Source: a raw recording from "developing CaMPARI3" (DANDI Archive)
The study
CaMPARI is a fluorescent calcium sensor that violet light converts permanently from green to red while calcium is high. Its fluorescence also dims reversibly on binding calcium, so active neurons get darker (opposite to GCaMP). The authors expressed CaMPARI1 and candidate variants in mice with viral vectors and compared them by two-photon imaging of visual cortex.

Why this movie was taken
It is one of many recordings made to compare sensors in vivo. This one shows CaMPARI1, delivered by local AAV injection, in primary visual cortex of a living P60 mouse (C8), after photoconversion. Whether stimuli were shown is not stated; depth and scale are not recorded. Excitation 950 nm. Left: fluorescence. Right: same area, fall below each pixel's 85th percentile in this clip, in noise units from 1 (black) to 13 (white), so dimming appears white. The clip runs 0 to 39.73 s, 150 frames about 0.27 s apart, each averaging 8 raw frames, smoothed in time and space. It shows the central 492x492 px, from late in the recording; the excerpt was selected using the authors' traces, so is not a random sample. No motion or bleaching correction; flickering mottle is noise, and movement, bleaching, stray light or vessel shadows can also show.

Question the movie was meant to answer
Does CaMPARI1 fluorescence change over time in this field and, if so, where, when and in which direction?

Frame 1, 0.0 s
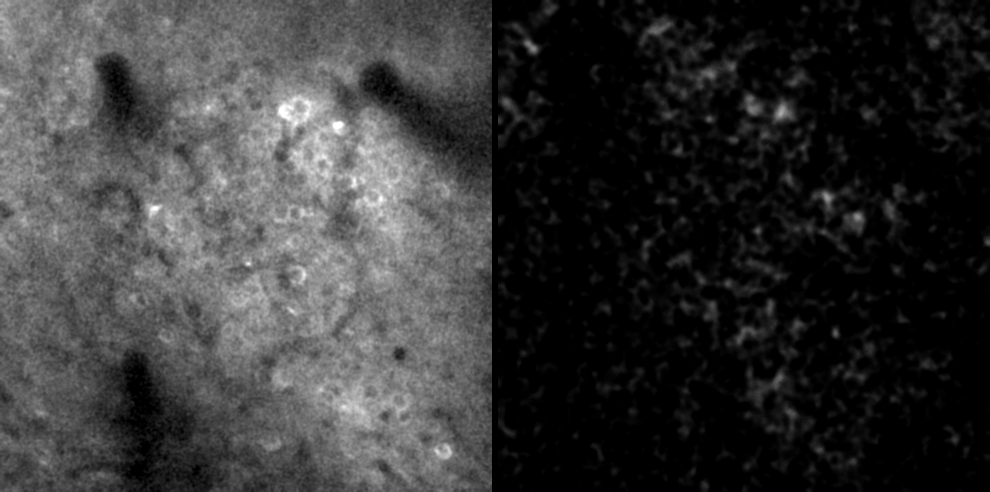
Neurons of mouse primary visual cortex carry CaMPARI1 here, lying in a neuropil of labelled dendrites and axons and fed by blood vessels. When a neuron fires, calcium enters through voltage-gated channels, then pumps, exchangers and buffers bring it back down. Calcium binding dims CaMPARI1 reversibly, so an active cell should darken and then recover. Violet light given earlier has already converted some sensor permanently; what is probed now is the reversible dimming, probably mainly of the remaining green form, since 950 nm favours it.

Many somata appear as rings, because the sensor fills the cytoplasm and is largely kept out of the nucleus. A few brighter or filled cells probably express more sensor, as local AAV delivery commonly gives uneven doses. The broad dark bars are probably vessels, which hold no sensor and shadow the tissue below.

Most of the field is near its bright reference level, consistent with low calcium. A few roughly soma-sized patches are modestly dimmed: a neighbouring pair, one over a bright filled cell that touches a prominent ring-shaped neuron and one over a fainter cell about two soma widths away, and others deeper in the labelled cluster. They may be neurons with raised calcium, but a single frame cannot separate that from noise; recovery over the next seconds would support calcium.

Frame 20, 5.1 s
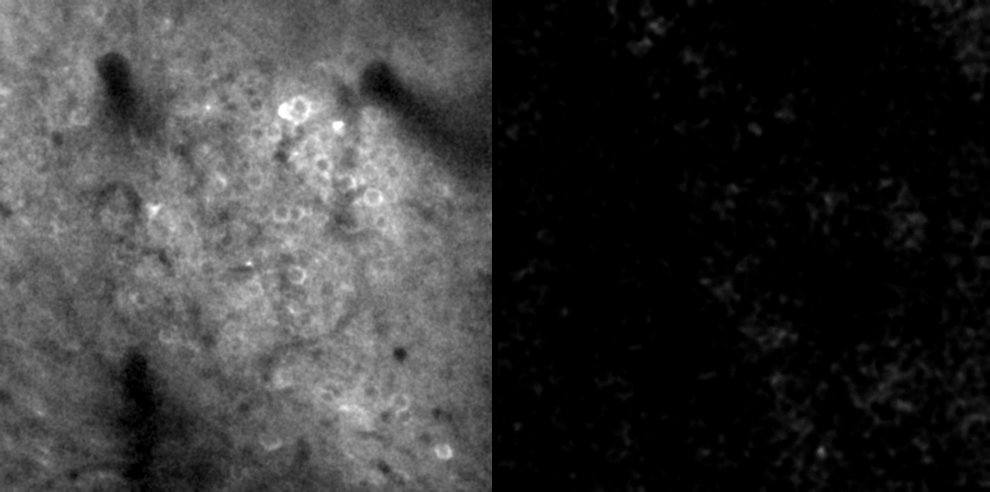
Two neighbouring neurons probably go through a calcium rise together and then clear it. CaMPARI1 in the bright filled cell and in the fainter cell beside it, on the side away from the prominent ring, is dimmest at 1.1 s, the fainter cell by about 13%. Evoked CaMPARI1 responses in this area are of similar size [PMC9871923]. The filled cell recovers steadily to near reference by 3.7–4.3 s. The fainter cell recovers partly by 2.1 s, dips slightly again at 2.9 s, and is close to reference only by about 5.3 s; its dimming is partly ring-shaped, as expected of cytoplasmic sensor. The prominent ring and another bright cell nearby do not dim comparably, which argues against movement. The slow return probably reflects sluggish calcium release from the sensor (0.29 per second for purified CaMPARI1 [PMC6202339]) as well as calcium clearance.

The event is wider than this pair. A bright punctum deeper in the field falls about 12% relative to its surroundings at 1.1 s and again, less, at 3.7 s. A structure farther out beyond the fainter cell falls about 7%, and a ring-shaped cell at the near edge of the large vessel about 5%. Shared input could explain this near-synchrony. The faint, widespread dimming also fades, perhaps from falling neuropil activity or a change in blood absorption. The deeper patches noted earlier mostly fade within a second and are weak evidence for activity.

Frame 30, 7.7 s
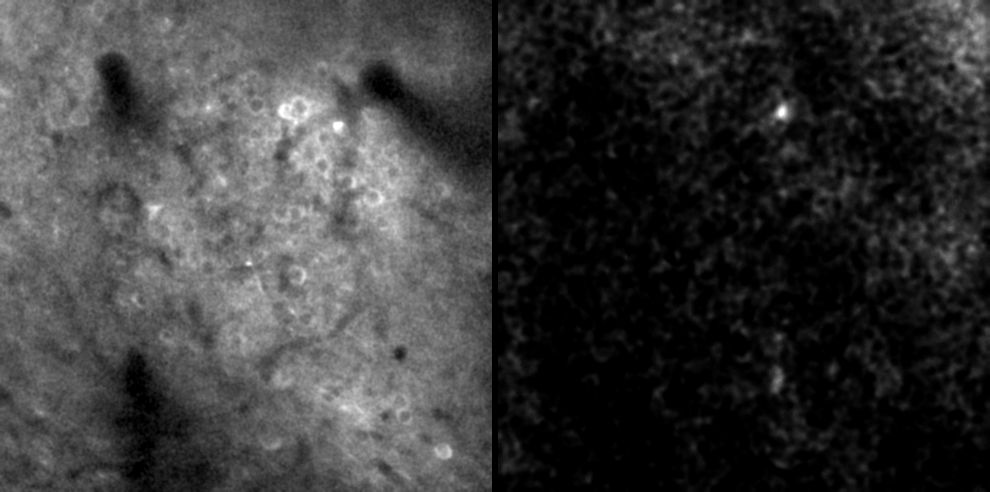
The bright filled neuron beside the prominent ring probably enters a second calcium rise, this time slowly. Its CaMPARI1 dims faintly over most of the soma at 5.6–5.9 s, more clearly by 6.4 s and strongly from 6.9 s, and has not recovered by 7.7 s, when it is about as dim as at 1.1 s. Repeated spiking could load calcium faster than pumps and exchangers remove it, and the sensor's slow calcium release would add up closely spaced spikes. The fainter partner from the first episode does not dim comparably, so any shared input does not recruit both cells every time.

The soma looks hollower by 7.7 s, but it did so to the same degree in the first episode. Dimming brings its centre below the level at which the image saturates, so hollowing follows from the signal and does not show a change of focus. Ring-shaped cells elsewhere do not change together. The angular dimming at 6.9–7.2 s could include a proximal process, but is too faint to assign.

Weaker dimming over a patch deeper in the cluster is less certain. The late, diffuse dimming, strongest beyond the large vessel, is better explained by more blood absorbing light above than by synchronous firing, though neuropil activity could add to it.

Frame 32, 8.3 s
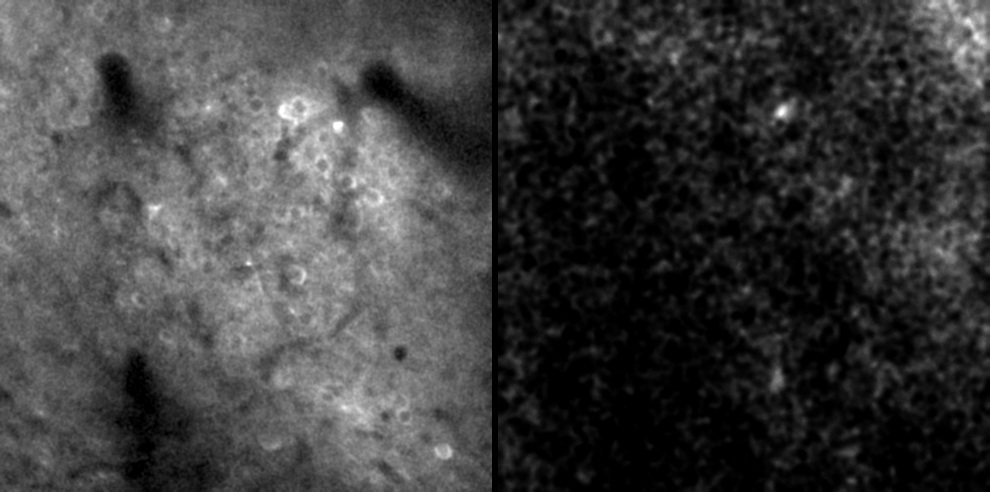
The bright filled neuron probably still holds raised calcium, with entry roughly balancing removal or clearance only beginning. Its CaMPARI1 has now been strongly dimmed for about 1.4 s and is at most slightly less dim by 8.3 s. In the first episode, recovery also took two to three seconds, so a slow decline would fit. The soma still looks hollow, as it does whenever it is dim. The fainter partner remains near its surroundings' level.

The diffuse dimming strengthens, both beyond the large vessel and in a broad patch of tissue on its near side. It spreads across neuropil without outlining somata, so more blood absorbing light above, or a slight change of depth, is likelier than many neurons firing together, though neuropil calcium could contribute. In other recordings of visual cortex, calcium-insensitive GFP shows such broad changes as surface vessels change calibre or oxygenation [PMC12119086]. The vessels in this plane do not measurably widen, but the surface vessels are out of view. The weak patch deeper in the field persists, still unresolved.

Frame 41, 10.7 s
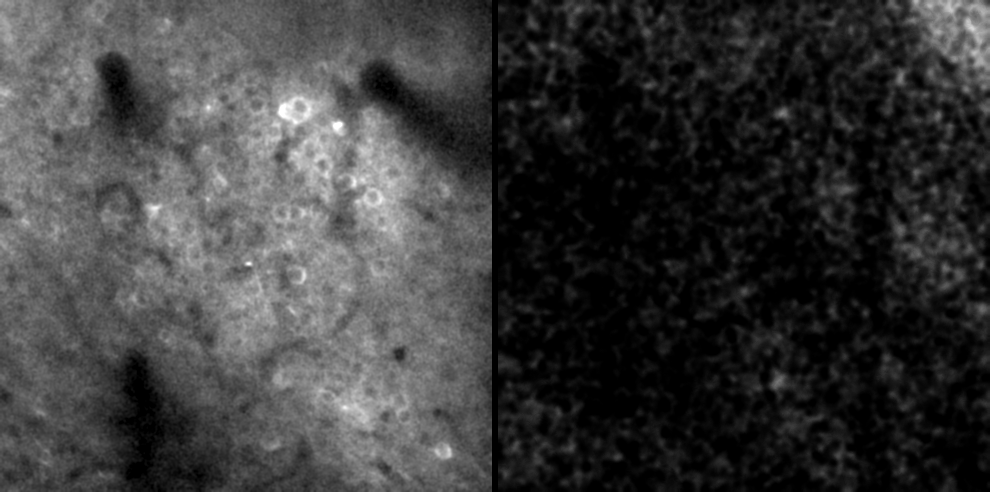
The bright filled neuron probably clears about half of its second calcium load. Its CaMPARI1 is still strongly dimmed at 8.5 s, then brightens steadily to about 10.1 s. By 10.7 s its dimming beyond that of the surrounding tissue is roughly half the peak and has stopped shrinking. This is slower than the first recovery, and fits pumps and exchangers outpacing calcium entry while some spiking continues, with slow release from the sensor stretching the tail. The soma looks fuller again as it brightens, as expected of a recovering signal.

The weak patch deeper in the cluster lies over a pale, soma-sized structure beside a thin vessel. It stays dim through 10.1 s and fades partly by 10.7 s, from either prolonged calcium or a slight change of depth.

The diffuse dimming spreads along the near side of the large vessel, then weakens. Its nearly straight boundary ignores cells and vessels, which argues further against coordinated neuronal firing.

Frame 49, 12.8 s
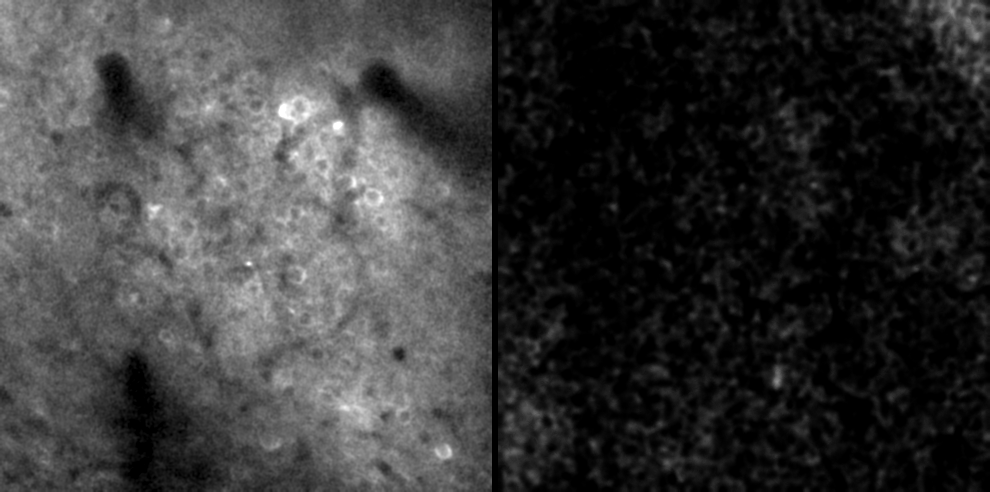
Most labelled neurons are near reference, consistent with low calcium and little strong firing, but the bright filled neuron still carries the tail of its second rise. Its CaMPARI1 stays moderately dimmed around 11.2 s and eases gradually, with about a third of the peak dimming left at 12.8 s. Continued sparse spiking and slow calcium release from the sensor could both prolong it. No comparable new soma-wide rise follows.

A weak patch of dimming among the small ring-shaped cells, between the filled neuron and the large vessel's near side, persists through 12.8 s and spreads toward the filled neuron while the wider field brightens. It is wider than one soma, so it could be local neuropil calcium, although uneven blood absorption remains possible.

The pale structure beside the thin vessel nearly leaves the dimming map by 11.7 s, then shows a narrow, elongated spot at 12.5–12.8 s. A small sideways movement could not dim it this much, so local calcium or a slight change of depth are the remaining readings. The diffuse dimming recedes, lingering mainly beyond the large vessel.

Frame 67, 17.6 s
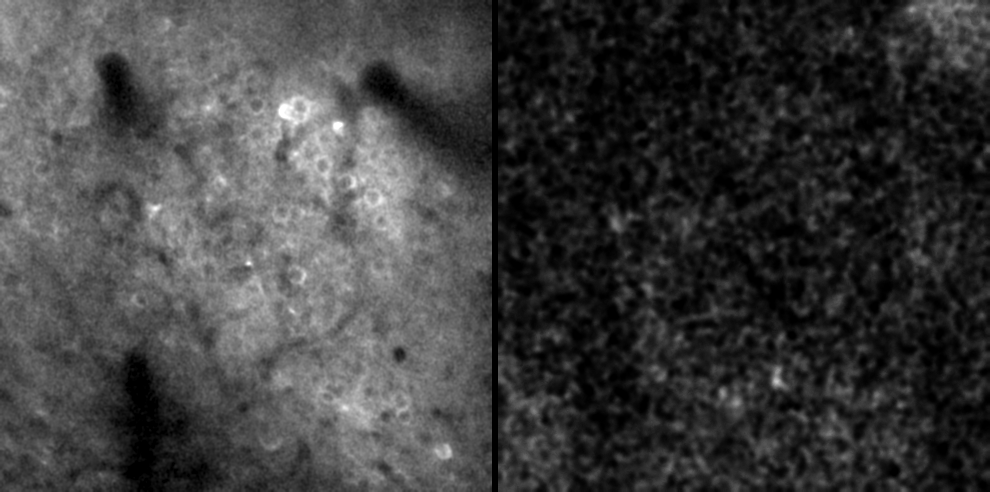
A few scattered cells probably have small calcium rises together at 13.3–14.9 s, then most labelled neurons return towards reference. CaMPARI1 in the filled neuron dims again around 14.4 s to nearly half the extent of its earlier rises and eases over the next two seconds. Small patches among the ring-shaped cells dim with it, and a compact spot near the large vessel falls about 6% and recovers by 15.5 s. The wider tissue changes little as these spots appear, which favours brief local firing over a common movement, though the signals are too small to be sure.

The pale structure beside the thin vessel keeps its compact dim spot from 12.8 to about 15.7 s, loses most of it by 16.8 s and regains it at 17.6 s. Calcium in a small soma or process could do this. At 17.6 s, however, the whole tissue dims weakly, and a dim patch appears over the cell inside the dark ring, across the cluster. Blood absorption or a slight change of depth explains the broad part better than widespread firing, so the pale structure's activity remains unproven.

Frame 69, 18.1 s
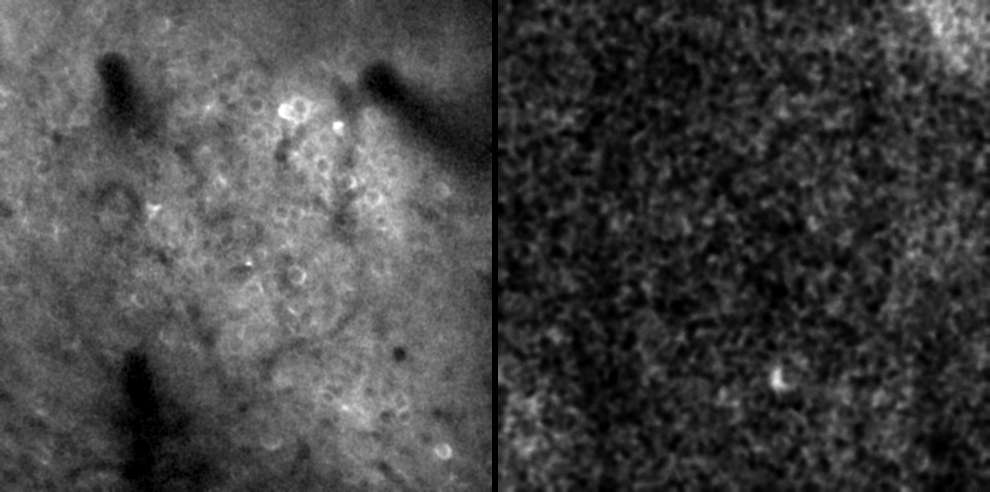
The labelled neurons show no new soma-wide calcium rise in this half second. In the bright filled neuron and its neighbours, CaMPARI1 dims little more than the tissue around it, as expected if calcium remains low.

The pale structure beside the thin vessel dims more strongly, and its spot becomes a clear crescent by 18.1 s, about 5% darker relative to its surroundings. Calcium in a thin rim of cytoplasm beside a nucleus could produce this shape. A sideways shift of a bright edge could not, because the tissue moves far too little, so local calcium or a slight change of depth are the likelier causes.

The diffuse dimming grows again beyond the large vessel and, more weakly, in the neuropil on its near side and across the field, without outlining somata. Its return to the earlier region fits a recurring change in blood absorption better than coordinated firing. The dim patch over the cell inside the dark ring fades, so it gives little evidence of activity there.

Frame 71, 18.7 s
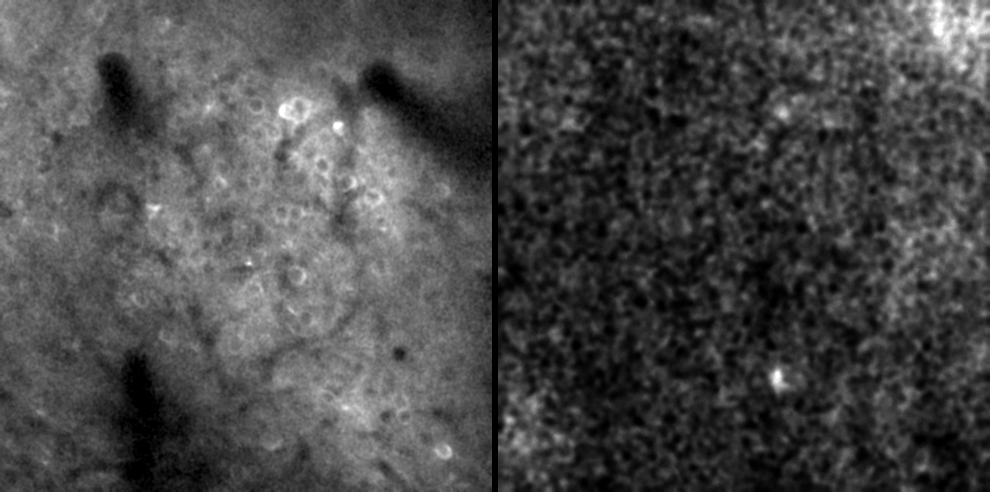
The bright filled neuron probably starts another calcium rise. Its CaMPARI1, little different from its surroundings at 18.1 s, dims faintly at 18.4 s and more by 18.7 s, pulling ahead of the tissue around it with a gradual onset like that of its second episode. Its soma also looks hollower, as in both earlier episodes, because its centre dims out of image saturation. A weak patch of dimming appears beyond the prominent ring as well, near the bright cell there, so the change is not confined to one neuron. Sustained dimming followed by a slow recovery would strengthen the calcium reading.

The pale structure beside the thin vessel stays strongly dimmed, its crescent now more compact; local calcium and a slight change of depth both remain possible. The diffuse dimming strengthens to its widest yet, a few percent over the whole field and most beyond the large vessel, still without outlining somata. Changing blood absorption is the likeliest cause, and it adds a broad background to the filled neuron's own signal.

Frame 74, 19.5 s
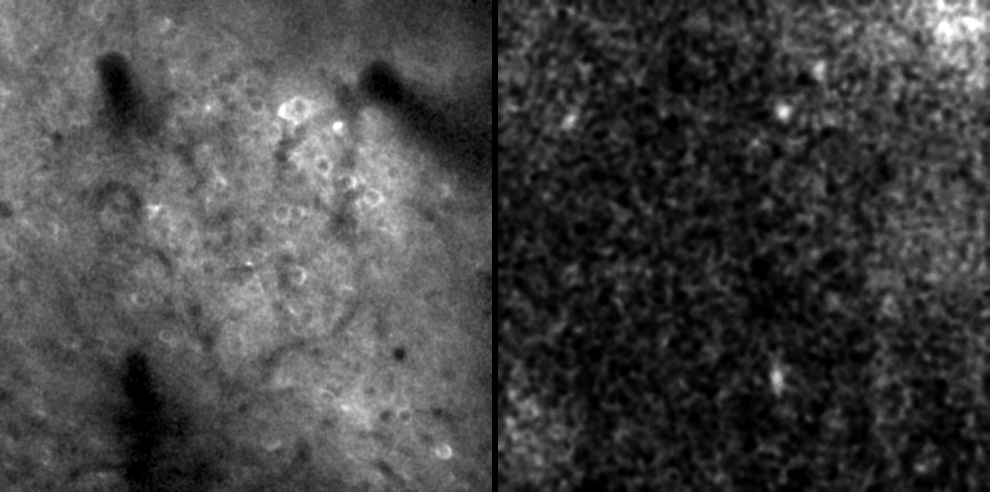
The bright filled neuron now more plausibly is in a third calcium rise. Its CaMPARI1 dims further from 18.9 s and stays clearly dimmed at 19.2–19.5 s, while the weak patch beyond the prominent ring fades. The change is therefore becoming more local, as expected if one neuron's calcium entry outpaces removal. The slow build-up resembles its second episode, and ring-shaped cells elsewhere show no matching change of shape. Recovery is not yet visible.

A second neuron probably begins its own rise. Between the prominent ring and the large vessel lies a faint ring-shaped soma, and CaMPARI1 there dims steadily from about 18.7 s, reaching about 6% below its surroundings by 19.5 s. Its onset trails the filled neuron's slightly. A small dim spot near the short vessel on the far side also becomes clearer but cannot be assigned to a soma.

The pale structure beside the thin vessel stays dimmed, but its spot narrows and weakens slightly, compatible with early calcium clearance or a small depth change. The diffuse dimming eases through much of the neuropil but persists beyond the large vessel, so a general change is a poorer explanation for the two local signals.

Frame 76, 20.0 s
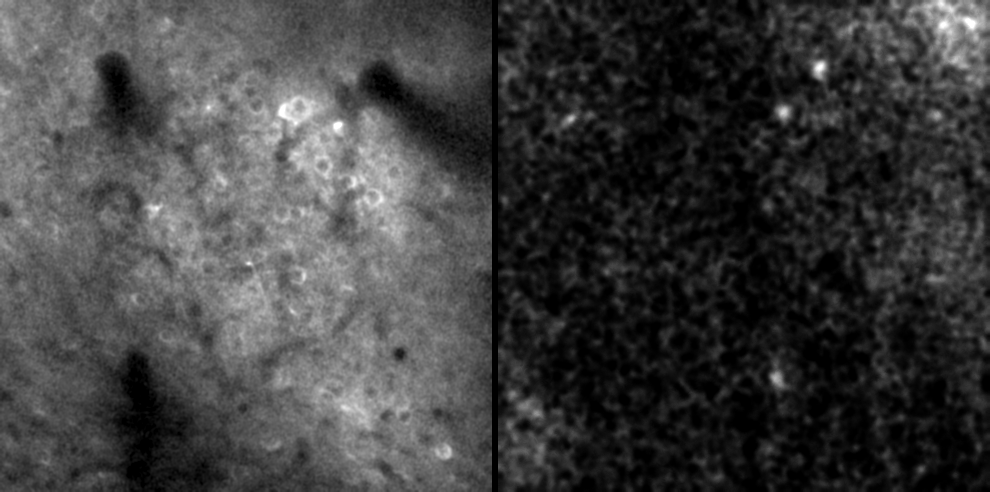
The faint ring-shaped neuron between the prominent ring and the large vessel is probably still loading calcium. CaMPARI1 there dims steadily from 19.5 to 20.0 s, until its soma-sized patch matches the filled neuron's in the dimming map, while the surrounding neuropil brightens towards reference. Its faint rim of cytoplasm disappears into the neuropil as it dims. That local build-up against a brightening background makes general drift or blood absorption a poor explanation.

The filled neuron probably still holds its third calcium load. Its CaMPARI1 stays clearly dimmed, with no real recovery by 20.0 s, as if entry and removal are near balance. The pale structure beside the thin vessel keeps weakening, through either calcium clearance or a small depth change, as does the spot near the short vessel.

A faint dim spot also appears within the large vessel's shadow, where a neuronal source is unlikely; weak spots therefore need caution. The diffuse dimming persists mainly beyond this vessel.

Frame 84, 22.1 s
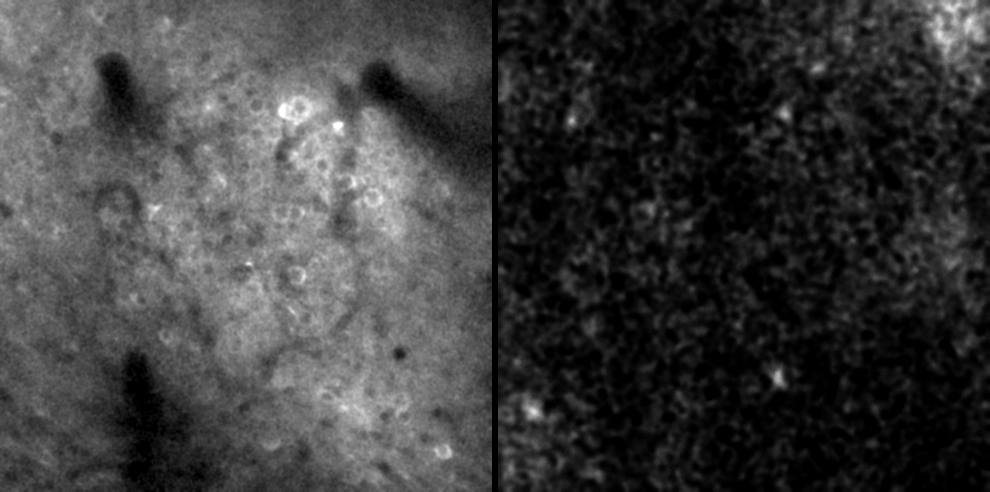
The faint ring-shaped neuron between the prominent ring and the large vessel probably reaches the peak of its calcium rise and starts to clear it. Its CaMPARI1 plateaus at about 20.8–21.1 s, near 11% below its surroundings, then recovers by rather more than half by 22.1 s. This is faster than calcium leaves purified CaMPARI1 [PMC6202339]; the warmth of the living brain may speed release, or a small depth change may have helped.

The filled neuron mostly keeps its third calcium load: its dimming eases only slightly from 20.3 to 21.9 s and begins to fall clearly around 22.1 s. The two neurons peak more than a second apart and recover at different rates, so one common movement explains both poorly.

The pale structure beside the thin vessel weakens, then dims again at 21.9–22.1 s, as do the short-vessel spot and a new one in sparsely labelled tissue beyond the third vessel. Their joint timing could reflect shared input or a common depth change, but sideways movement is too small to produce it. The vessel-shadow spot vanishes, and diffuse dimming persists beyond the large vessel.

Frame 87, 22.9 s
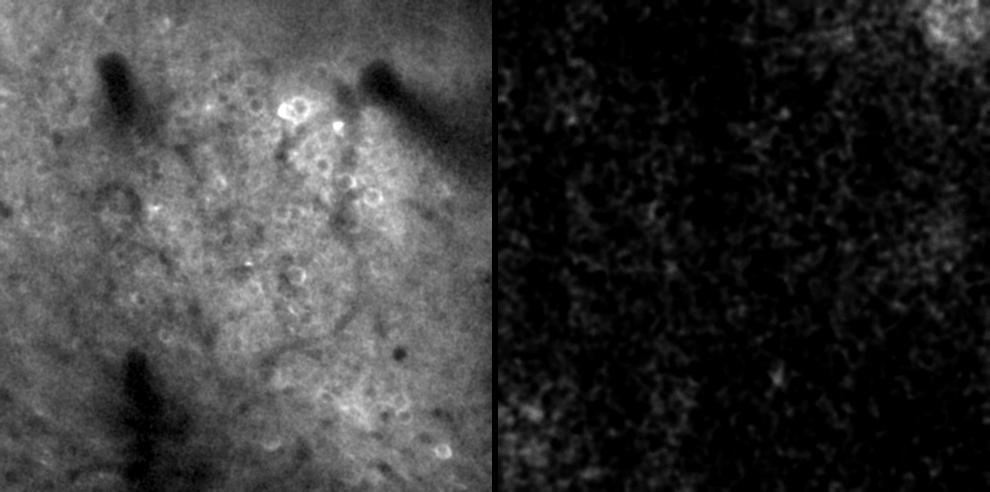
The recent calcium rises are probably clearing, while most other labelled neurons sit at low calcium. In the bright filled neuron, CaMPARI1 brightens steadily from 22.4 s, but a little under half of its third peak remains at 22.9 s. The faint ring-shaped neuron toward the large vessel recovers further, and its rim of cytoplasm is visible again at 22.9 s, with about 3% of dimming left. Both fit the tail of calcium clearance and slow release from the sensor. The whole field also brightens toward reference over the same second, so part of these last steps is shared, but both cells are still dimmer than the tissue around them.

The pale structure beside the thin vessel, the short-vessel spot and the spot beyond the third vessel ease together, much as they had deepened together. That shared timing across distant places suggests a common cause, whether depth, blood absorption or input, rather than separate calcium rises, though a weak spot remains on the pale structure. Diffuse dimming persists beyond the large vessel, with a fainter patch on its near side, without outlining somata, as blood absorption would leave.

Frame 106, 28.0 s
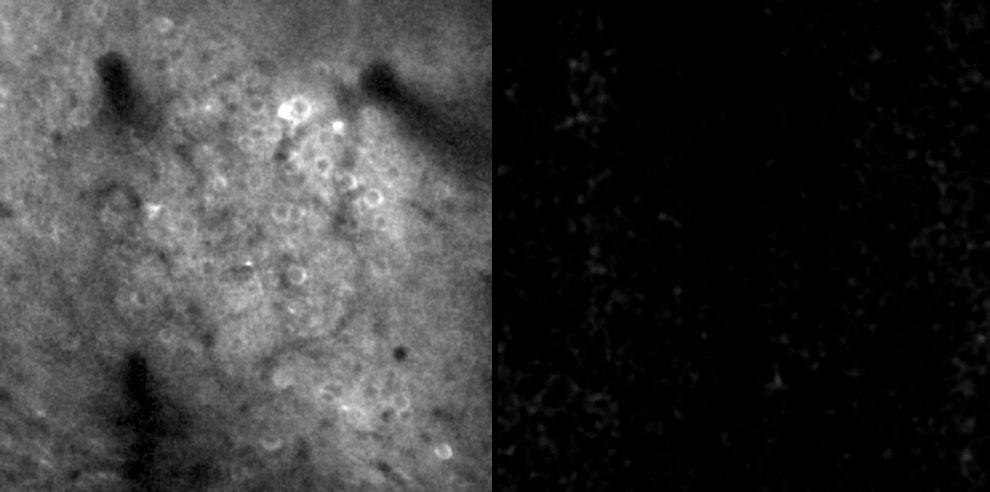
The labelled neurons settle into a quiet spell, with calcium probably low and little strong firing. CaMPARI1 in the bright filled neuron finishes recovering by about 24.3 s and, apart from a faint wobble near 27.5 s, stays at its brightest level. The fainter partner stays near reference, while the faint ring-shaped neuron toward the large vessel keeps a 2–3% tail until about 25.6 s. The long quiet stretch after three likely rises is what intermittent bouts of firing would give, though brief spikes could go undetected.

The diffuse dimming beyond the large vessel and in its near-side neuropil fades by 24.5 s, and almost the whole field reaches reference by 25.6 s. Falling neuropil calcium could contribute, but less blood absorption above better explains so broad a recovery. It also argues against bleaching as the main cause of the earlier dimming. General brightening could hide small calcium rises.

The pale structure's spot disappears as a bright rim shows along its vessel side, then returns weakly at 27.2–28.0 s as that rim dims. Calcium in a rim of cytoplasm could do this, as could a slight depth change. Faint mottle beside the short vessel is too weak to assign to cells.

